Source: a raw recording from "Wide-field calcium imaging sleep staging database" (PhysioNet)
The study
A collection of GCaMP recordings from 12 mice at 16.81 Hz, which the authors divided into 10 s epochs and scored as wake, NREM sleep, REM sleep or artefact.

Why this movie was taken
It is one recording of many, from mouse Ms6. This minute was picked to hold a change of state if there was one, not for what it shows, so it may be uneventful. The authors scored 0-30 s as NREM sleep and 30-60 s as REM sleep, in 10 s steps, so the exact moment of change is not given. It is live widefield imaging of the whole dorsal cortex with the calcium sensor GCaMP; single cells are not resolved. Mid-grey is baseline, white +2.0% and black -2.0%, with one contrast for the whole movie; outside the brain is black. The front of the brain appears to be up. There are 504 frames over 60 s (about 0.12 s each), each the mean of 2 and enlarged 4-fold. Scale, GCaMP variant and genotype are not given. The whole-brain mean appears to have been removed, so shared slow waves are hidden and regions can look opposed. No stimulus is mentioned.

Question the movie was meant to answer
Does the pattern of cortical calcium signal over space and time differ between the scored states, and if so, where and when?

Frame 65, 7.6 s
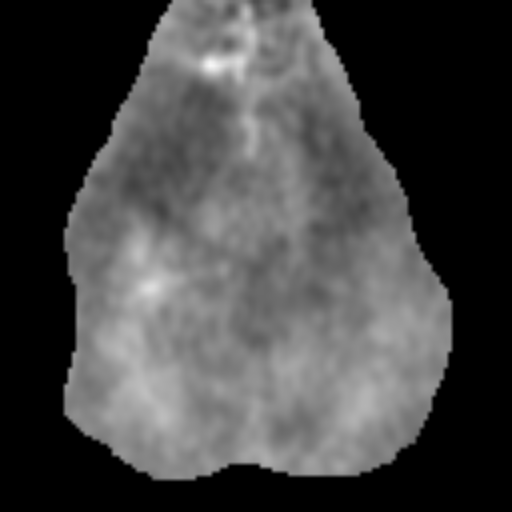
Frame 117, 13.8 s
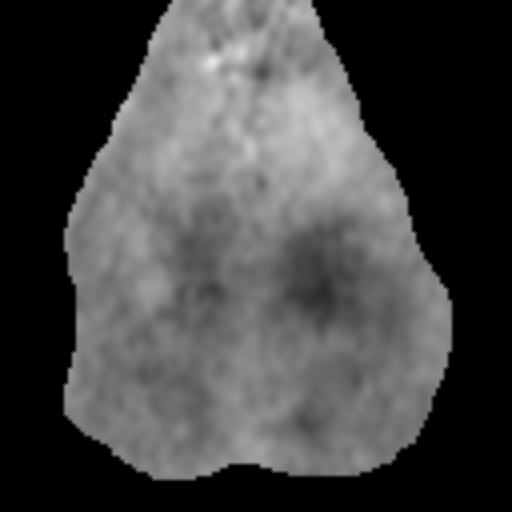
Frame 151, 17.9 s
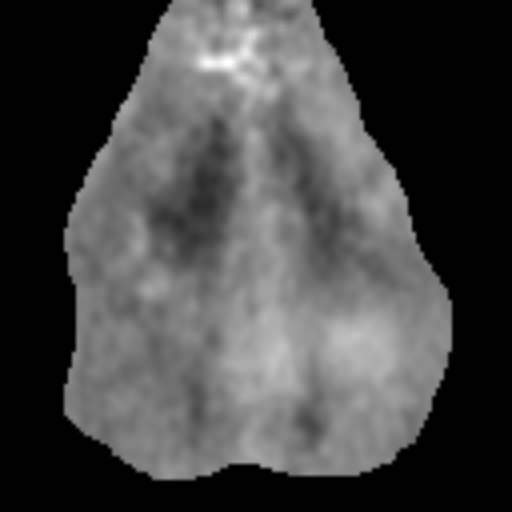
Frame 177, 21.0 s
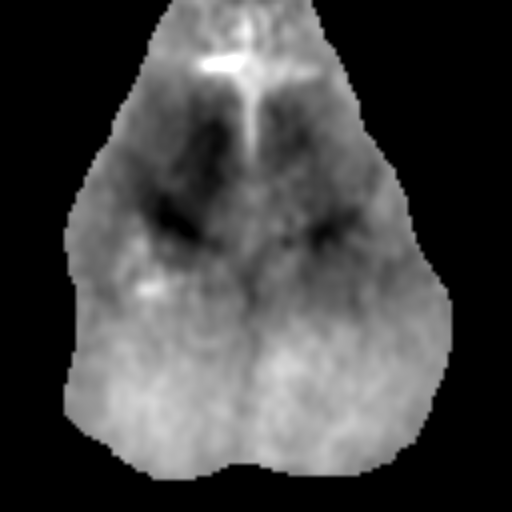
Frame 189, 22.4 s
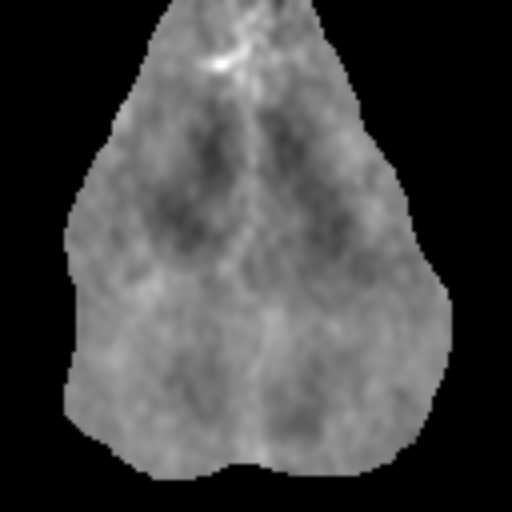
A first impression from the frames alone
The spot that dips deepest in NREM is also the brightest in REM: a focal site whose sign follows state. Seen in frames: one compact posterior site is the deepest focal dip in many scored-NREM frames (5.1, 6.8, 13.6, 15.4, 17.1, 23.9, 25.6, 26.5 s) and still slightly low at 32.4 s. From 35.1 s to the end, what looks like the same site is the brightest focus and remains when surrounding activity fades (57.5, 58.1 s). A weaker partner does the same across the midline. The notes treat the low spot and the bright spot as possible vessels but do not join them as one site that reverses sign. Inference: this could be a high-gain patch (denser expression, thinner overlying blood) that amplifies any visual network change, or a real medial visual hub that is silenced in NREM down states and driven in REM. A pure blood-volume signal is less natural because the NREM dips are brief, though it could account for part of the long REM rise.

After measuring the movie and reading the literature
Bright REM spot is slow drift, not switch
In one mouse, a small patch at the back of the cortex rose more than its neighbours from non-REM to REM sleep in 3 of 3 recordings, but it was dimmer than zero on average in non-REM in essentially only 1 of 3, and it also drifts on its own within a single state, so its sign does not reliably follow sleep state.

First, what went against the claim. For 'sign follows state' the site must be dark in NREM and bright in REM in repeated bouts, and must not change as much within one state. Its NREM mean is clearly negative in 1 of 3 Ms6 transitions (-0.58% in fc3; -0.02% in fc9; +0.30% in fc4). Measured against its surroundings, it also drifts within a state: -0.21 between NREM halves in fc3, +0.17 in fc4, -0.11 in fc8, +0.19 between wake halves in fc8 and -0.11 between REM halves in fc9, mostly extreme among posterior sites. Fc9 NREM (+0.05) and fc4 NREM after 10 s (+0.01) were quiet. A reflectance or raw-fluorescence test cannot be run here.

What is seen. In Ms6_fc3 the deepest NREM dip and the REM maximum are the same small site, about 1.4 pixels apart, with no meaningful image shift. It is the posterior local minimum in 26 of 30 NREM seconds and the maximum in 23 of 25 late seconds, with a weaker mirror partner. The REM-minus-NREM map, which needs no zero, peaks within about 2 pixels of it in 3 of 3 REM transitions of this mouse and not in the one wake transition. In Ms10 it was found in 0 of 2 movies.

How much neighbours explain. The spot follows its ring (r 0.89-0.95, first half, 4 of 4 Ms6 movies). One gain is not enough: an added rise from NREM to REM has the same sign in 3 of 3 under four slope estimates. Only in fc3 (0.38-0.59) is it larger than the within-state changes. The fastest activity peaks about 10 pixels further forward, so the extra signal is slow. The mirror site also rises in wake, the spot does not.

Could the preparation of the data cause it? Global-mean removal and per-run baselining can set the zero, hence the apparent negative NREM; that this happened is inference. They would not make a spot-versus-ring contrast if applied uniformly. Clipping at +2% hides late REM values, making them lower bounds. The minutes were selected to contain a state change, so any slow drift falls across it. The frame averaging does not matter at these time scales.

What is untested: cause. Blood volume rising first in retrosplenial cortex in REM is published (PMC13408869) and over-correction could give brightness; genuine slow calcium is not excluded. Residual lag was inconsistent.

The nearest opened paper, PMC9653484, already reports occipital/retrosplenial dominance in REM and NREM alternation between REM-like and opposing patterns. What is left is a small drifting focus in one mouse. The claim goes no further than Ms6.

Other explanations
1. Blood volume, vessel or imperfect haemodynamic correction as main source of the slow drift: about 45% (a mechanism within the main account). For: compact, slow, not tied to state; REM blood rise begins in retrosplenial cortex (PMC13408869). Against: more blood should dim uncorrected fluorescence, so a bright REM spot needs over-correction or a below-average rise; lag of the slow part is inconsistent (+0.60, +0.48, -0.60, +0.12 s); two-sided partner; no consistent noise signature of a dim spot. Decisive test, reflectance and raw fluorescence, cannot be run.

2. Pure constant gain (expression or thin blood): about 10%. For: one slope leaves about 10% (fc3, clipped) and 8% (fc9) of variance. Against: 25-28% left in fc4 and fc8; offsets survive four slope estimates, including ones that correct for noise dilution; fast-signal gain peaks elsewhere, near (95,75).

3. Distinct neural hub silenced in NREM and driven in REM: about 8%. For: offset of the same sign in 3 of 3 REM transitions. Against: within-state changes as large in 2 of those 3; NREM mean not clearly below zero in 2 of 3; the mirror site also rises in wake (fc8 +0.09, 98th percentile), while the spot does not (-0.04, 19th).

4. Motion or different sites: <3%.

5. Global-mean removal: moves the zero and can make large regions look opposed; it cannot create a spot-versus-ring contrast if the same value is subtracted everywhere (inference). Other spatially varying processing not excluded.

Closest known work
Nearest: PMC9653484 (Nat Commun 2022; passages opened). Same: widefield GCaMP in mice, whole-recording mean as baseline, global signal removed; occipital/retrosplenial dominance in REM; NREM alternates between REM-like and REM-opponent patterns. Captions of Figs 1d-e, 5 and 6 suggest regional versions; figures not viewed. Differs: no small focus or spot-versus-ring test in the passages read. Left as new: only a compact focus in one mouse, with slow drift.

PMC13408869 (passages opened): blood volume rise in REM starts in retrosplenial cortex. Same transition and place; differs, not calcium.

PMC7758068 (passages opened): blood volume and arterioles increase in NREM and REM; differs, no comparable focal map in the passages read.

PMC12119086 (passages opened): vessel dilation occludes GFP fluorescence; differs, not sleep.

PMC11116703 (not opened, abstract only): retrosplenial contribution under anaesthesia.

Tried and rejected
- My own first reading, that the excess offset is REM-specific: rejected as unproven after within-state controls.
- Slope dilution by noise as the cause of the offset: four slope estimates (ordinary, 1-s smoothed, opposite-hemisphere instrument, reduced major axis) give the same sign.
- Matched-ring bins: fc9 +0.16 to +0.22, fc4 +0.25 to +0.36 (some bins n=5), fc8 wake +0.03 to -0.16; the fc4 bins include its early dark seconds, so are inflated.
- High-frequency noise as a proxy for raw brightness: 99th percentile in fc3, 18th-48th in the other three; not consistent.
- Clipped late-REM regressions (fc3 slope 0.43) not used.
- First focus map had mask-edge artefacts; redone.
- Ms10: NREM minimum, REM maximum and REM-minus-NREM peak do not coincide as one medial focus in either movie.
- 'Only about 252 distinct' frames: no alternating duplicates found.

